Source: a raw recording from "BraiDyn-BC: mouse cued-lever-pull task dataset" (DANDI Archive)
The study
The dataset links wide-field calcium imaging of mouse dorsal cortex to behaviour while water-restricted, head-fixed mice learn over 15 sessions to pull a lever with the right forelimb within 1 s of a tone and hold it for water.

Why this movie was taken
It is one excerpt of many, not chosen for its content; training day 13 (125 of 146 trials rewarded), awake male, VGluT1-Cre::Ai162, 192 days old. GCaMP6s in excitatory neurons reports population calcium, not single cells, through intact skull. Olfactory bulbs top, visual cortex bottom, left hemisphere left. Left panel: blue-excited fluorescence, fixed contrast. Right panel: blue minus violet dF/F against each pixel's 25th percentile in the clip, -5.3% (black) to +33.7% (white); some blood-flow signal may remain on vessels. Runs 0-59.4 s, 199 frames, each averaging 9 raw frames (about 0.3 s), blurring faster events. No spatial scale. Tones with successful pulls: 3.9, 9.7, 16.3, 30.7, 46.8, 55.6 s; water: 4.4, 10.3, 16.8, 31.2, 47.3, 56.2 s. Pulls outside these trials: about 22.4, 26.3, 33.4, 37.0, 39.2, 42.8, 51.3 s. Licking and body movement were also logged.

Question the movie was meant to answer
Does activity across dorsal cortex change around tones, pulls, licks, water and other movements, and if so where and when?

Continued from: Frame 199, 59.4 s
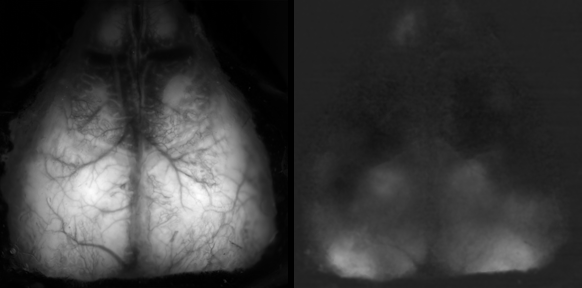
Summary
Excitatory neurons in this mouse's dorsal cortex alternated between two network patterns, separated by widespread lows. The first accompanied all six rewarded trials. Bilateral frontal and lateral sensorimotor cortex rose just after the tone, often weakly (4.2, 9.9, 16.8, 30.9, 55.8 s). Around reward, limb-trunk somatosensory cortex and lateral, probably face or barrel, foci joined (10.2, 17.7, 32.1, 47.4 s). Frontal calcium then fell while limb-trunk cortex persisted (about 6.0, 19.8, 33.3, 48.6, 57.9 s). Limb-trunk cortex declined after the logged lever release in every trial, usually halving about 1 s later, as expected if body or forelimb feedback outlasts motor drive.

The second pattern engaged visual, retrosplenial and frontal cortex and left limb-trunk cortex lowest. It flared near uncued pulls (22.5, 25.8, 39.3, 42.9 s) but also when no pull coincided (36.3, 45.3 s). The bursts at 22.5, 39.3 and 42.9 s rose within a frame or two and mostly collapsed within a second, through shared thalamic, callosal or arousal drive, or as interictal-like events known from some GCaMP6 lines (PMC5604087). Lows often followed (24.6, 40.8, 44.4 s), measured against each area's own lower quartile. The clip ends with visual cortex dominant (59.4 s).

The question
Partly. Activity clearly changes around cued, rewarded pulls: frontal-motor and lateral sensorimotor cortex rises before water (4.2, 9.9, 30.9, 55.8 s), then limb-trunk cortex strengthens and outlasts it (17.7, 19.8, 48.6, 57.9 s). Uncued pulls vary: three accompany broad bursts (22.5, 39.3, 42.9 s), those at 37.0 and 51.3 s smaller ones (37.5, 51.6 s), and the 33.4 s pull a frontal-lateral step within a reward bout. Licks were logged with only some of them (22.6, 26.6, 43.0 s), so licking is not required. In rewarded trials licking began with the pull or before water in five of six; in the third, frontal cortex rose before the first lick. The movie cannot separate tone from pull, because every tone led to a successful pull and each frame averages 0.3 s. Nor can it isolate water from licking and lever holding, which overlap. The mainly bilateral responses do not isolate a right-forelimb command. Leftover blood signal may affect the slower dips.

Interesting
1. Limb-trunk cortex forms a matched trough during bursts (22.5, 39.3, 42.9 s), then holds or fills in as the rest falls (22.8, 39.6, 43.2 s). It still gains about 7-12%, so it is driven less than its neighbours, not bypassed. Weaker shared input or local inhibition could explain this, with later filling from body feedback. The trough is well supported; its cause is uncertain. Inhibitory-neuron imaging and paw tracking, with forelimb nerve block, could test this.

2. Visual bursts can precede a pull (25.8, 36.3, 39.0 s) or occur without one (45.3 s), and those at 25.8 and 45.3 s came while the body was nearly still. No visual lead was seen at 42.6 or 51.0 s, so confidence that they favour pulling is low. Abrupt cortex-wide bursts also occur in this mouse's earlier sessions but not in two other mice recorded on the same training day, so they may be peculiar to this animal. Local field potentials would test for interictal-like activity; pupil and face recordings, repeated in darkness, could separate arousal, movement and visual input.

3. The olfactory bulbs follow cortical activity by about 0.6 s on average, rising as uncued bursts fade (22.8, 39.9, 43.5 s). Bulb output neurons track sniffing in awake mice (PMC3610170), so sniffing may resume as the bursts end. The timing recurs, but the sniffing explanation is a guess. Nasal airflow recording, with trial-shuffled comparisons and haemodynamic controls, could test it.

